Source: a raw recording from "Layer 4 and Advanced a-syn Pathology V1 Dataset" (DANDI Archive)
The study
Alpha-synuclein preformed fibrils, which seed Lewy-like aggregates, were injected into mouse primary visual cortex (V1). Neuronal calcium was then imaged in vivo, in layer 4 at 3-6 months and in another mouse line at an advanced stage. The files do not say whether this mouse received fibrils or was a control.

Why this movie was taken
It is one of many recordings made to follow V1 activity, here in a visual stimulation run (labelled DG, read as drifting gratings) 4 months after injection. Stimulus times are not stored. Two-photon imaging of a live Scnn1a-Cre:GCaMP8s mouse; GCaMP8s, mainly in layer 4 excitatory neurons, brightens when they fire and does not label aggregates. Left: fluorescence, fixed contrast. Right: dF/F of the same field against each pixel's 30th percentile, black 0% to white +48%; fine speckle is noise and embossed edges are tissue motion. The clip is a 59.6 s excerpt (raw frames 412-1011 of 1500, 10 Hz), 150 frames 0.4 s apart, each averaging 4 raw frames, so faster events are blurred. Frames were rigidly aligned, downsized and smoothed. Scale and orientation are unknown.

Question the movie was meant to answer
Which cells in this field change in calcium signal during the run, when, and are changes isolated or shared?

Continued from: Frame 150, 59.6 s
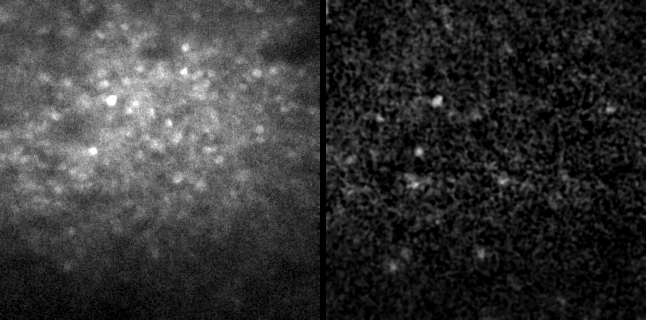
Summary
Layer 4 excitatory neurons of V1 receive thalamic visual input and pass it to one another and to upper layers; GCaMP8s reports the calcium that enters when they fire. Here a few cells fired at a time, in staggered bouts, on top of field-wide swells that returned about every 4 s. The isolated neuron near the dim margin was active through much of 0-11 s, overlapping a stronger neighbour from 8.0 s, and again at about 21-23, 37-43 and 46-47 s. A neuron beside the dark patch fired at about 11.6-19 s; the "long-firing neuron" (27-37 s and 41-45 s) sits at the same position, so they are probably one cell. Separated somata jumped together by 13.6 s and again by 54.0 s, then faded at different times. One soma of a touching central pair was active from about 31 s, and dominated again from 49.2 s to the end. The diffuse swells were larger in the centre (about 19% between brightest and dimmest frames) than in the dim margin (about 12%), and the cells stayed in register through them, so tissue movement is not their main cause; light or blood absorption may still contribute.

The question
The movie answers much of this. Selected neurons clearly change at different times: at 12.4 s a few somata stand out against a field below baseline, and at 59.6 s a different set is active. There is also a shared component. The mean signal peaks at a period of 3.9 s, and about 48 of 76 detected somatic onsets fall in the same 1.6 s part of a 4 s cycle, more than chance predicts. The joint onsets at 13.6, 40.8, 49.2 and 54.0 s came with field-wide rises. A component near 4 s also appears in four other grating recordings, including one from this mouse (clearly in three), but not in this mouse's spontaneous run a month earlier. Visual pacing is therefore the best reading. It remains an inference, because stimulus times are not stored, and unequal durations show that a shared trigger does not set the whole response.

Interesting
1. Two neighbouring somata beside the dark patch rose together at 11.2-11.6 s and, at the same positions, again at 27.2 s. They could share tuning or input. I am fairly sure of their identity, unsure of the cause. Trial-aligned correlations would test shared tuning; paired recordings, a synaptic connection.

2. Some neurons stayed active for several seconds, including the long-firing cell for about 9 s. This could reflect prolonged drive, recurrent excitation or altered excitability. Fibril-seeded mice showed more frequent and larger calcium transients in somatosensory cortex (PMC8643497), but this mouse's treatment is unknown. Elevated calcium is clear; continuous spiking is probable. Stimulus timing, faster unaveraged traces and comparison of fibril and control mice would help.

3. Cells differ in how far they follow the swells. The isolated cell, a central cell and a cell beside the vascular gap rise with them even after their local surround is subtracted (correlations about 0.4-0.55), whereas the long-firing cell does not (about 0.1). Different tuning or different input could explain this. I have moderate confidence, since one minute holds only about 15 cycles. Stimulus times, a structural marker for light and motion, and running and pupil records would test it.

